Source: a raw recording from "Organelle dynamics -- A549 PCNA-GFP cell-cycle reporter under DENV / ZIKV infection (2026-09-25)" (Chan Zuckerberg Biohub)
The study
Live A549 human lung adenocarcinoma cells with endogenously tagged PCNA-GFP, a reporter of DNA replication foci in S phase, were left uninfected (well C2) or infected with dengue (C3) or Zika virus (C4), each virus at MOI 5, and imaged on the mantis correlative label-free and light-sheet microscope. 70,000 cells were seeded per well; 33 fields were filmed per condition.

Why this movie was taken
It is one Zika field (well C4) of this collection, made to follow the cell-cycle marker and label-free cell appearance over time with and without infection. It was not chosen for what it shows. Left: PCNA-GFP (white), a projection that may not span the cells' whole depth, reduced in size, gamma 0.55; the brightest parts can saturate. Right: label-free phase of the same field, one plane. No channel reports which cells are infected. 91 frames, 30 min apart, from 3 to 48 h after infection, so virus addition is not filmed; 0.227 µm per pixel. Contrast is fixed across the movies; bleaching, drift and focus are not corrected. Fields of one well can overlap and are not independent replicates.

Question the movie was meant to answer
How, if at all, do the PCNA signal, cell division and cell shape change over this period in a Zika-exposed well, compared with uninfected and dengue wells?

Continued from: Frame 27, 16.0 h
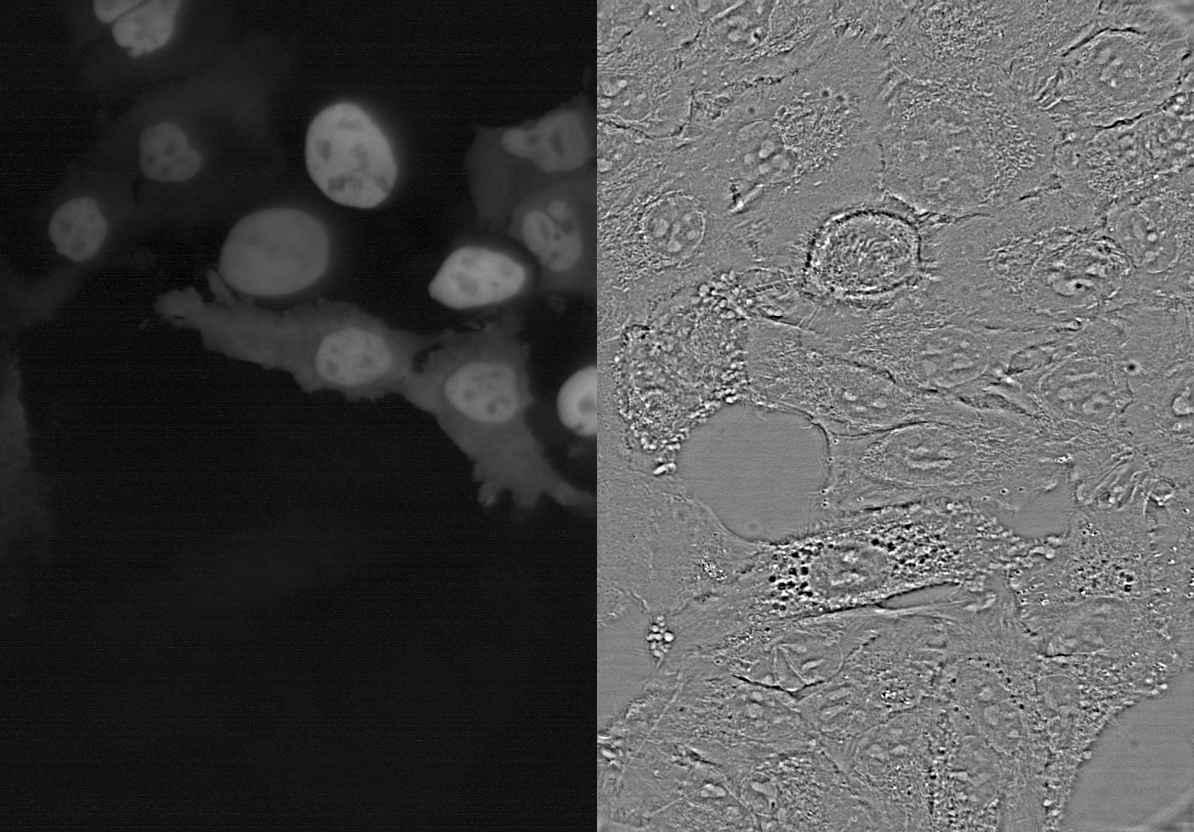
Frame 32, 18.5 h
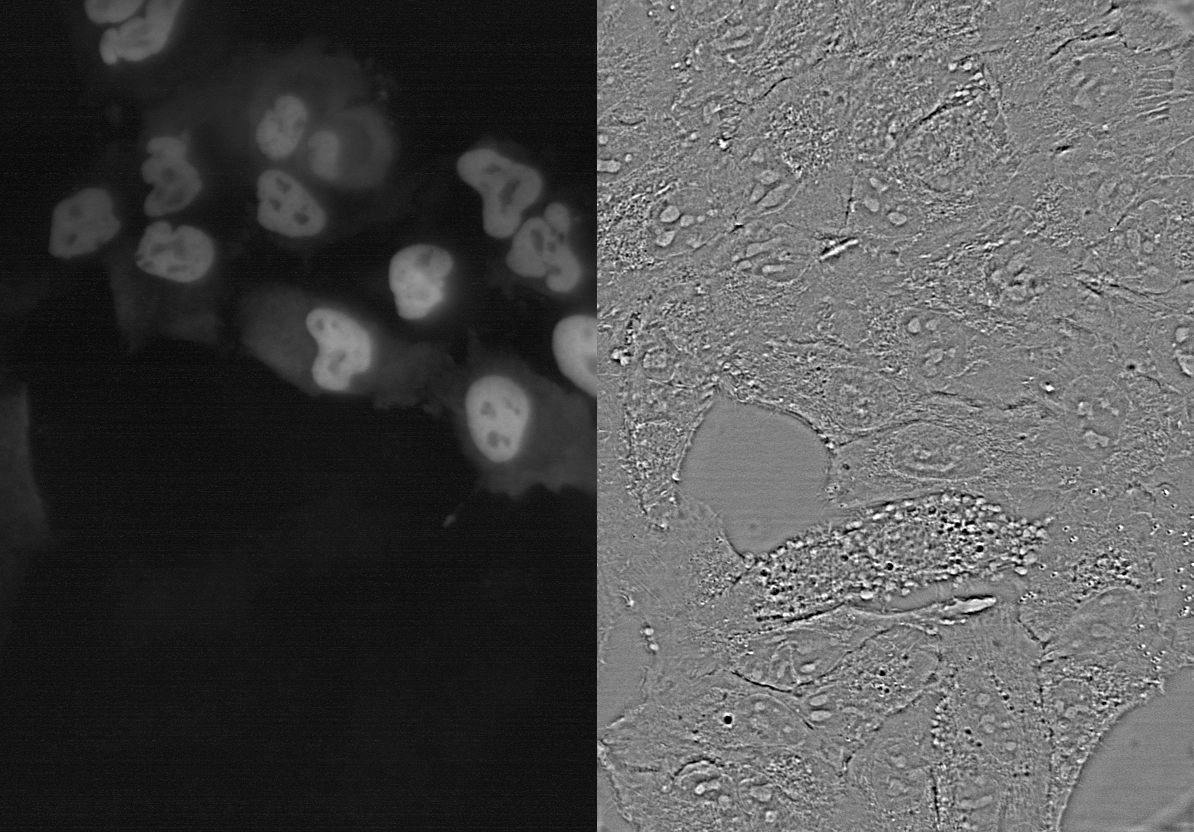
The last of the three central G2 cells divides, completing their near-synchronous passage through mitosis. Its large nucleus is intact at 16.5 h; by 17.0 h PCNA fills a contracting body, which becomes spherical and then splits by 18.0 h. At 18.5 h PCNA is concentrating in two re-forming nuclei, one daughter still rounder than its sister. Its G2 lasted roughly 3–4 h, again without a long arrest.

The neighbour that was mitotic at 16.0 h is a blebbing pair by 16.5 h, and both daughters have nuclei by 17.0 h. The older daughters' nuclei enlarge and regain PCNA around dark nucleoli. With no clear replication foci, they are probably in G1, though several are indented or lobed.

The vesicle-packed, poorly tagged cell rounds on retraction fibres by 17.5 h, then respreads, blebbing, by 18.0 h as its faint PCNA-GFP appears to separate into two patches. It probably divided, so its vesicles need not signal death. This still does not reveal whether any cell is infected.

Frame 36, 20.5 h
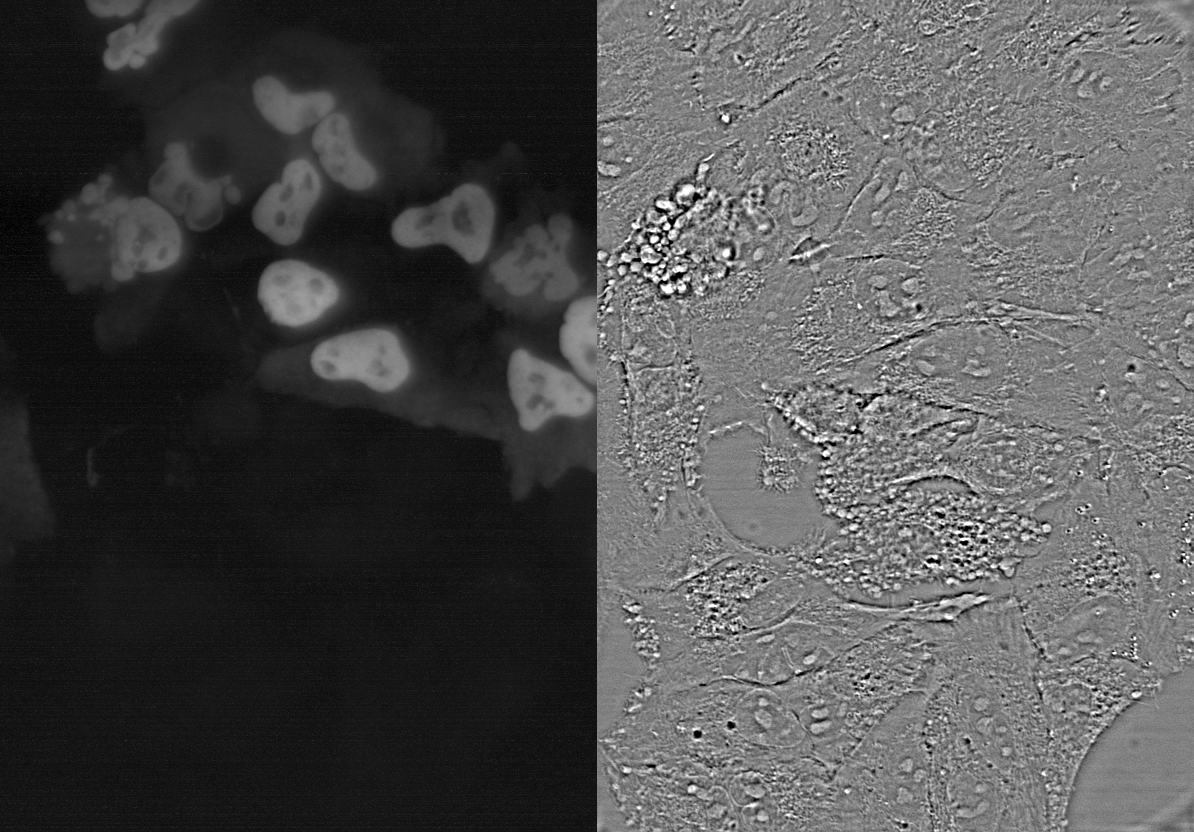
The first likely cell death appears. Between 20.0 and 20.5 h the leftmost tagged cell collapses into a dense cluster of blebs in phase, its nucleus loses its outline, and PCNA spreads into the body and small round blebs. It is probably a daughter only hours out of mitosis. Its nucleus carried no replication foci beforehand but had already narrowed and put out a bud by 19.5–20.0 h. Renewed mitosis so soon is unlikely. Apoptosis is more likely, though no death marker confirms it.

The right-hand lobed nucleus also dims at 20.5 h as cytoplasmic PCNA rises, although its lobes persist. This suggests envelope leakage, perhaps rupture or early death. Another lobed nucleus curves around a granular, PCNA-poor perinuclear zone. Other work finds that flaviviruses gather host ER into perinuclear replication compartments (PMC10754076), but post-mitotic lobing or ordinary organelles could also explain this shape.

The other daughters remain without foci, consistent with G1. Among poorly tagged cells, a sphere and a blebbing pair appear at 20.0 h, then flatten: probably at least one division. Infection remains unproven.

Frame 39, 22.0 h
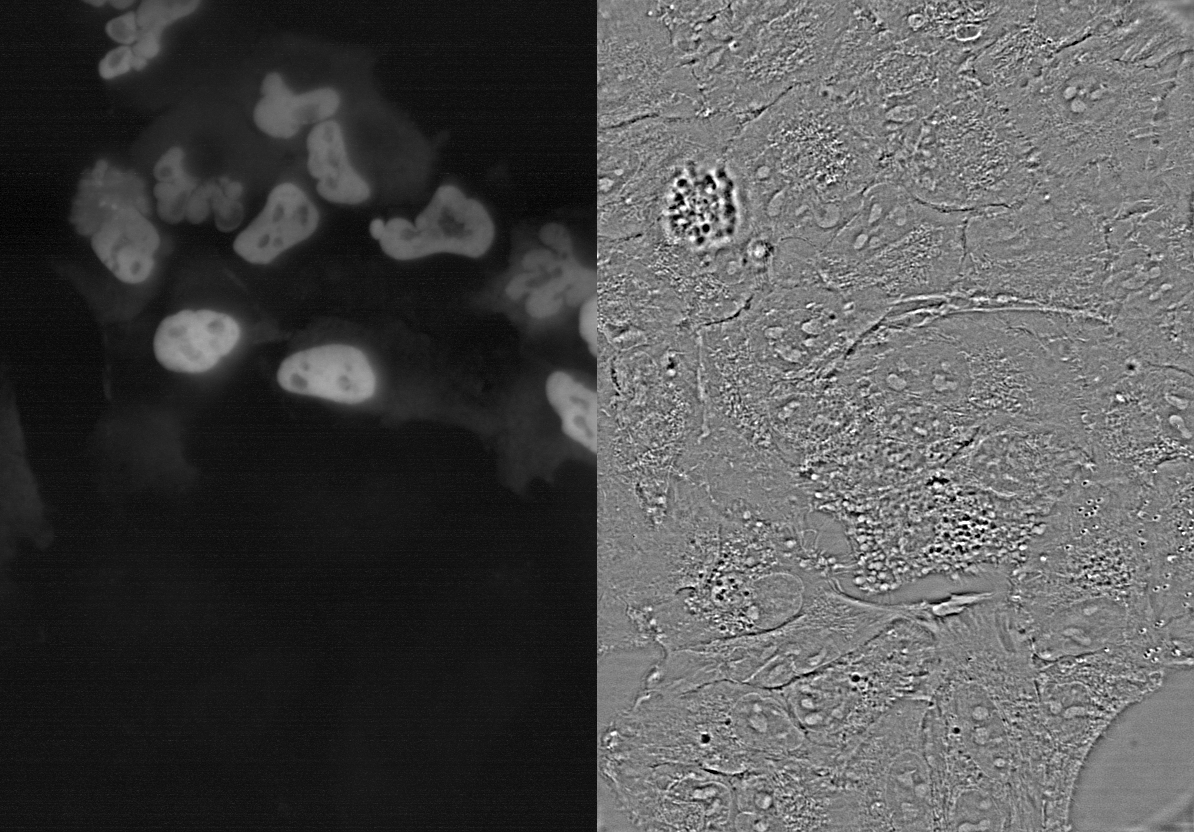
The dying cell at the left has condensed into a corpse. Its bleb cluster shrinks to a compact, dense body by 21.0 h and does not respread by 22.0 h, unlike the blebbing cells that had just divided. That strengthens the case for apoptosis. The nucleus pressed against it stays intact, so death has not spread to that neighbour.

Two surviving nuclei deform further. The left-centre nucleus divides into rounded lobes around a granular, PCNA-poor zone, and the right-centre nucleus narrows at one end and forms a small bud by 22.0 h. Perinuclear organelles pushing on the nucleus, a weak lamina or cytoskeletal force could cause it; Zika compartments are possible but unproven. Lobing left from mitosis also remains possible, because lobed daughters persist for hours in an uninfected field of this experiment. The right-hand lobed nucleus keeps its outline and most of its PCNA, arguing against imminent death.

The two brightest nuclei shift leftward as vesicle-rich, poorly tagged cells flatten and nearly close the central gap. Tagged nuclei show no clear replication foci, still consistent with G1.

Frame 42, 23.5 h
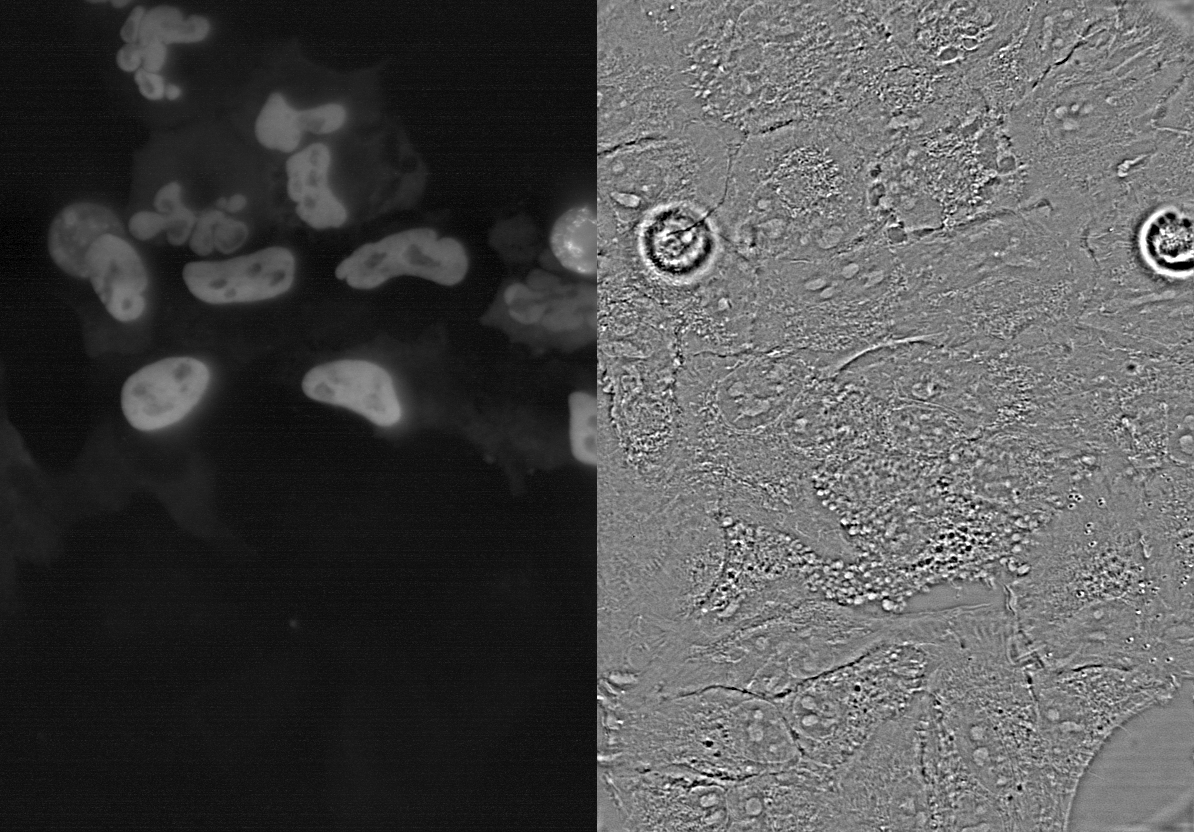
The left-hand corpse completes its collapse, and a second round, probably dying cell comes into view. By 22.5 h the bleb cluster has become a smooth, highly refractile sphere, as expected of a late apoptotic body detaching. It still holds diffuse PCNA, so its membrane has probably not fully ruptured. At the right edge, another refractile sphere appears by 22.5 h and carries bright PCNA specks by 23.5 h. Specks in a rounded body fit condensed or aggregated protein in a dying cell better than replication or mitosis, but its history is out of view.

Beside that sphere, the right-hand lobed nucleus loses much of its PCNA between 22.0 and 23.5 h while its cell stays flat and keeps PCNA in the cytoplasm. Envelope leakage is the likeliest reading, though a depth shift could add to it. The right-centre nucleus loses its bud and smooths into a crescent. The left-centre nucleus stays divided into lobes. Between the two uppermost central nuclei and their cell margin, PCNA-poor voids appear in the cytoplasm from 23.0 h, as phase shows a beaded edge. Vacuolation or retraction could explain this; a Zika effect is unproven.

The remaining nuclei still lack replication foci, consistent with G1.

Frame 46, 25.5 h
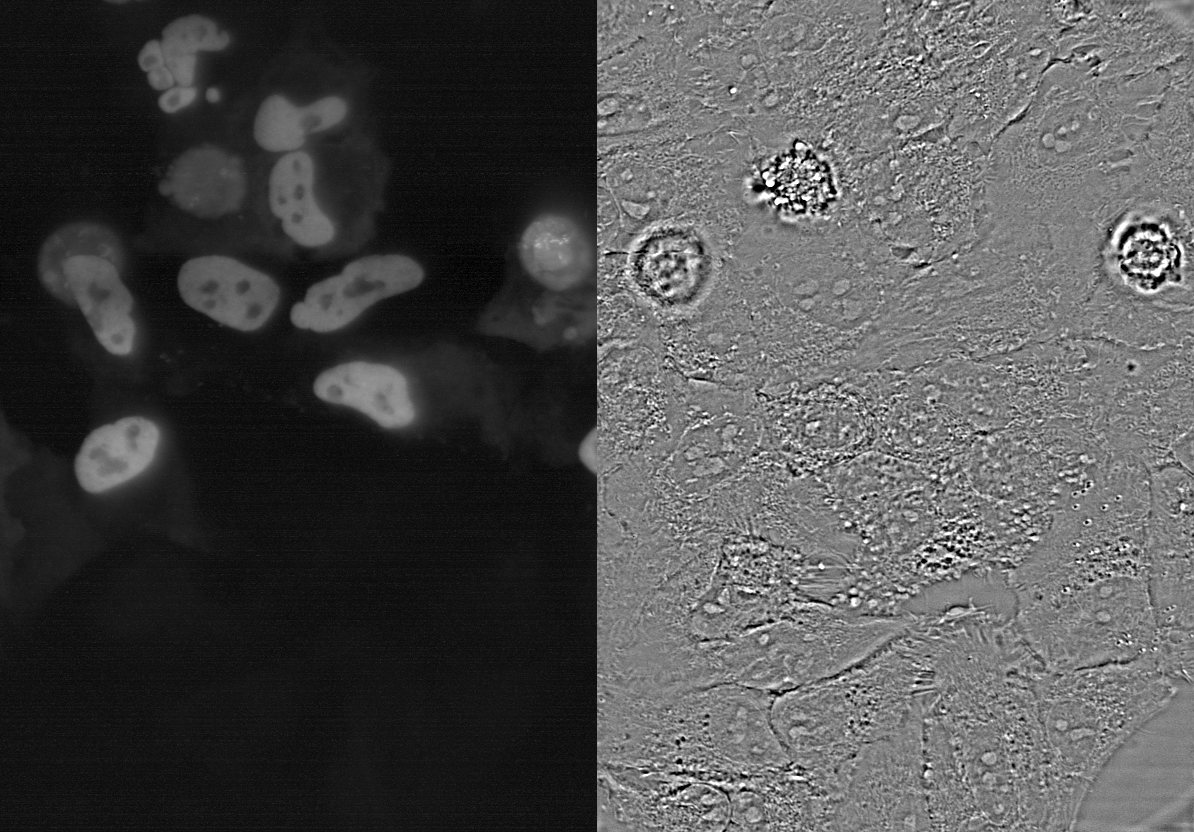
A third cell dies, and it is the left-centre cell whose nucleus had been divided into lobes. Those lobes stay intact until 24.5 h. By 25.0 h they have broken into a tight cluster of small PCNA-bright clumps while the cell contracts into dense blebs, and at 25.5 h it is a compact body with diffuse PCNA and a few specks. Nuclear fragmentation before PCNA disperses fits apoptotic collapse better than mitosis, though no caspase or DNA marker confirms it.

The right-hand lobed nucleus fades further, and from 24.0 h most of its lobes are only slightly brighter than the cytoplasm. Its cell remains flat, so nuclear PCNA retention fails there without collapse. Lobing is not a sure sign of either fate: the lobed nucleus at the top keeps its outlines and signal. Zika-driven death is plausible at this time, but mitotic errors or culture stress remain alternatives.

The right-edge sphere stays round with bright specks for another two hours, supporting death over mitosis. The left corpse still holds PCNA. In the uppermost central cell the margin smooths and its voids fade, so they did not herald collapse. Other tagged nuclei show no clear foci, consistent with G1 continuing roughly 7–10 h after division.

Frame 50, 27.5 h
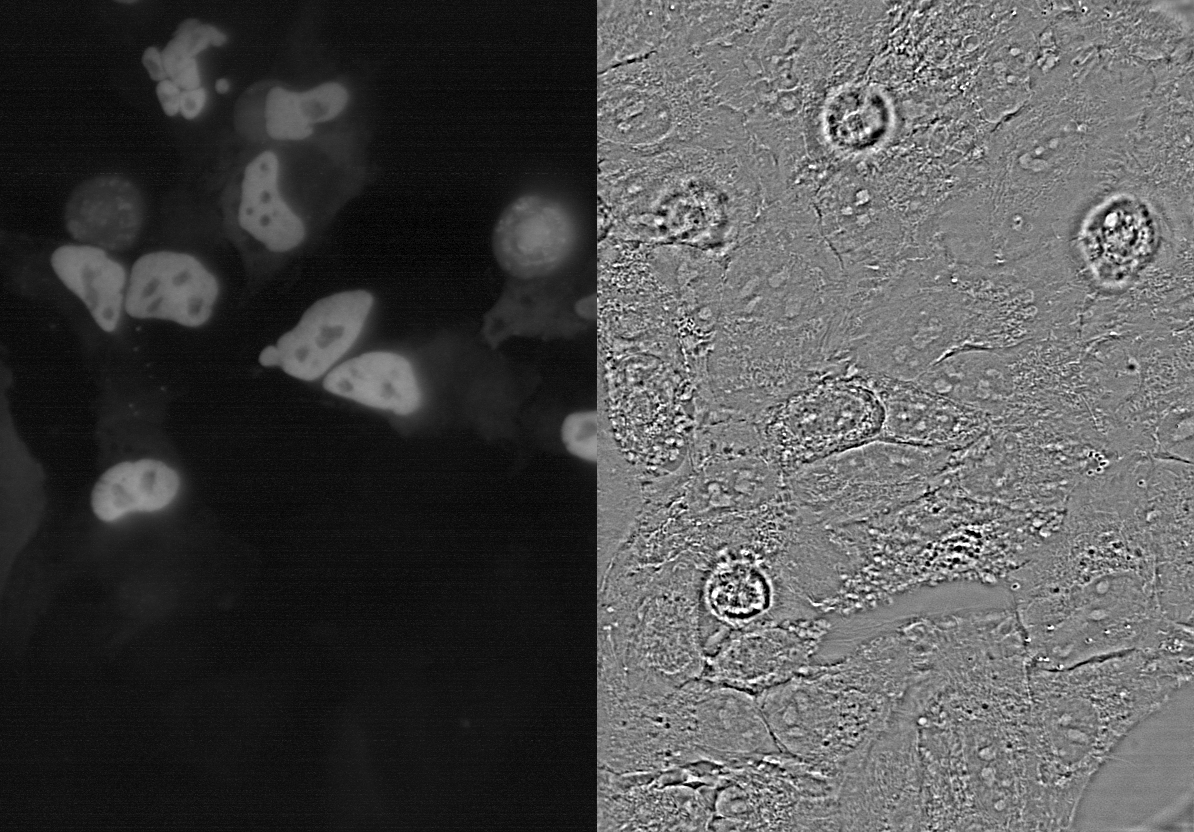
Death now reaches the poorly tagged cells. A granular, attached cell beside the narrow gap collapses into a cluster of blebs at 26.0 h, condenses by 26.5 h and is a compact refractile body by 27.0–27.5 h. Failure to respread over 1.5 h favours apoptosis over mitosis, making it the fourth probable death.

The cell that had fragmented its nucleus becomes a smooth sphere by 26.5 h and slides partly across the uppermost central nucleus, as expected of a detaching corpse. The left corpse loses its bright phase rim and much of its diffuse PCNA while specks persist. That could be late membrane rupture, or a focus shift.

Division probably continues: directly below the new corpse, a smooth cell with faint diffuse PCNA is round at 27.0 h, then respread by 27.5 h, though daughters are not resolved.

The right-centre nucleus again forms a rounded bud, so its deformation fluctuates, perhaps through local envelope weakness. Tagged survivors remain free of replication foci, consistent with G1. Zika's role in these deaths remains unproven.

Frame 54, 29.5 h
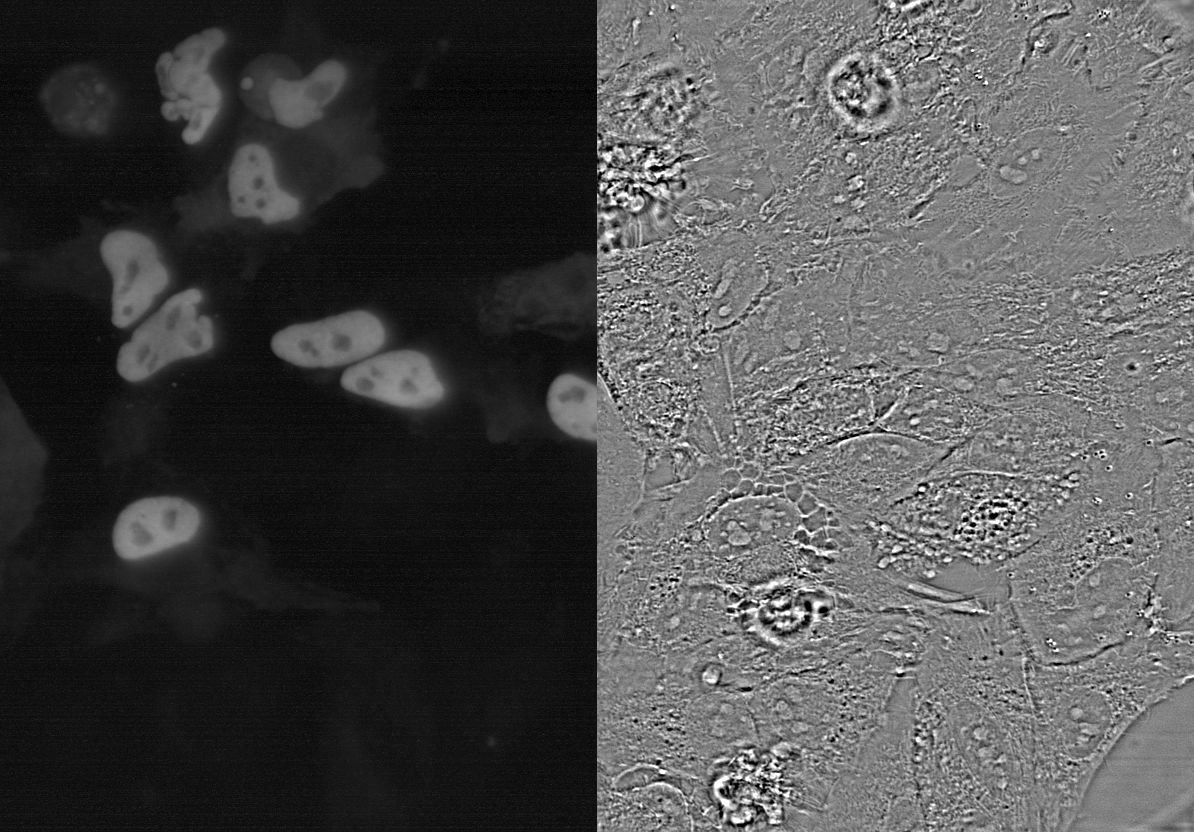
A tagged cell at the lower left of the sheet is now filling with vacuoles. A few clear compartments appear above its nucleus at 28.0 h, then multiply and enlarge into a honeycomb along its upper and right sides by 29.0–29.5 h, with PCNA-poor holes above the nucleus. Its nucleus stays smooth and intact, so this is not apoptotic collapse. In other human cells Zika drives ER-derived vacuolation before paraptosis-like death, which makes this the most suggestive sign so far, but swollen endosomes or osmotic stress could look alike.

The right-edge corpse swells a blister by 28.0 h that holds diffuse PCNA without specks, consistent with late membrane failure, and is gone by 29.5 h, probably detached. Poorly tagged cells at the left and bottom edges form dense bleb clusters by 29.5 h; mitosis or death is undecided.

The right-centre nucleus resorbs its bud by 28.5 h, while a left-centre nucleus becomes notched into lobes. No replication foci appear roughly 11–14 h after division, so G1 or arrest continues.

